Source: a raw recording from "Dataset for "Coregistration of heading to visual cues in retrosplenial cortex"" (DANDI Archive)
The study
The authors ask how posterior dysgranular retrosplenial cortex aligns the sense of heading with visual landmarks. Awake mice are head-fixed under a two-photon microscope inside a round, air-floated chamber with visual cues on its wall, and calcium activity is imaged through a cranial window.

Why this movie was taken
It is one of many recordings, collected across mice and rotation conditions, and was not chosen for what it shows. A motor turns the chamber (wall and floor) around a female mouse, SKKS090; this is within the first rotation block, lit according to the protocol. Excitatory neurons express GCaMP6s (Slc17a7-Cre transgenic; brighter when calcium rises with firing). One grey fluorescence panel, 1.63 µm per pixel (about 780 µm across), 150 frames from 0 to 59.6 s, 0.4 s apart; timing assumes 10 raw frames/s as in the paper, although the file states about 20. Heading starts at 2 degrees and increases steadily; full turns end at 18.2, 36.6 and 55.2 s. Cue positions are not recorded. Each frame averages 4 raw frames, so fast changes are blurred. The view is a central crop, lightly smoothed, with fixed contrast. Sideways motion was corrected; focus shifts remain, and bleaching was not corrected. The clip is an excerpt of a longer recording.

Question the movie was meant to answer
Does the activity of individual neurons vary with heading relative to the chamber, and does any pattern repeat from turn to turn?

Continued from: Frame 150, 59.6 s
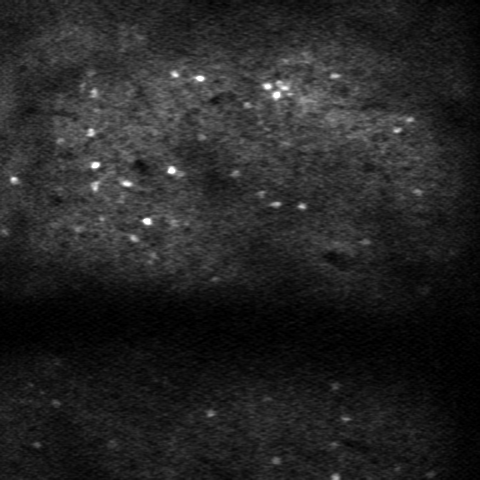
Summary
In other work, retrosplenial excitatory neurons combine visual landmarks with thalamic heading signals. Here the head is fixed, so cues, floor movement or behaviour must drive any change. Spiking admits calcium, and GCaMP6s reports it as a fast rise and a decay lasting a second or more.

Activity stayed sparse, and its membership kept changing. In turn one (0 to 18.2 s), groups of cells were recruited at about 2 to 3 s and again at 10.4 to 12 s, while others, such as the soma right of the dark central patch, stayed bright across a third of a turn or more. In turn two (18.2 to 36.6 s), smaller recruitments came at about 21 to 22 s and 28.8 s, mixed with stepwise dimming at 21.6, 24.8 and 28.0 s that probably reflected depth shifts. In turn three (36.6 to 55.2 s), a few cells rose together at 38.8 s, and at 46.4 to 47.2 s some twenty somata and the neuropil brightened together. Activity was still reshuffling at 59.6 s.

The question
The movie answers this partly. Individual neurons clearly vary during rotation, and most show no repeat: across the population, activity tied to a single heading per turn is no stronger than chance. A pattern does recur twice per turn in a minority. The left-edge soma brightened early in each turn (near 50, 85 and 40 degrees) and again near 200 to 225 degrees on all three. The lowest soma of the upper-right stack did so near 215 degrees on all three turns, weakly on the second, and between about 25 and 75 degrees in turn one, turn three and the start of turn four. A dim soma in the opposite hemisphere behaves similarly, though its late-turn-three response is weak.

Over all cells, the twice-per-turn component is stronger than under 1% of random alignments of the turns would give, and 2 to 4% once shared texture changes are discounted. The evidence is modest. Another recording of the same plane in this mouse shows no such component, although these cells were dim there. Dysgranular retrosplenial cells with two opposite preferred directions are known from two-fold symmetric spaces (PMC6055052, PMC9761682), but the cue layout here is not recorded. Movement or arousal repeating with the rotation remains possible.

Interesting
1. Recruitment clusters at about 40 to 75 and 185 to 240 degrees on each turn, though weakly early in turn three. Cells may respond to two similar views, or the mouse may move at two points of the rotation. Confidence in the recurrence is moderate, in its cause low. Known cue positions, darkness trials, many more turns and body tracking would separate these.

2. The active population changes over tens of seconds. The soma across the midline is bright until about 28 s and nearly gone by 48 s; only about half of the cells prominent in turn one remain so after 41 s. The neuropil texture drifts steadily too, so slow movement in depth probably contributes alongside changing firing. Volumetric imaging would separate them.

3. At 46.4 s the largest recruitment coincides with a neuropil brightening of about a tenth and an abrupt texture change. A movement or arousal event could excite the network and shift the brain in depth at once. Confidence in the joint event is high, in movement low. Pupil and body tracking with a structural second label would test it.

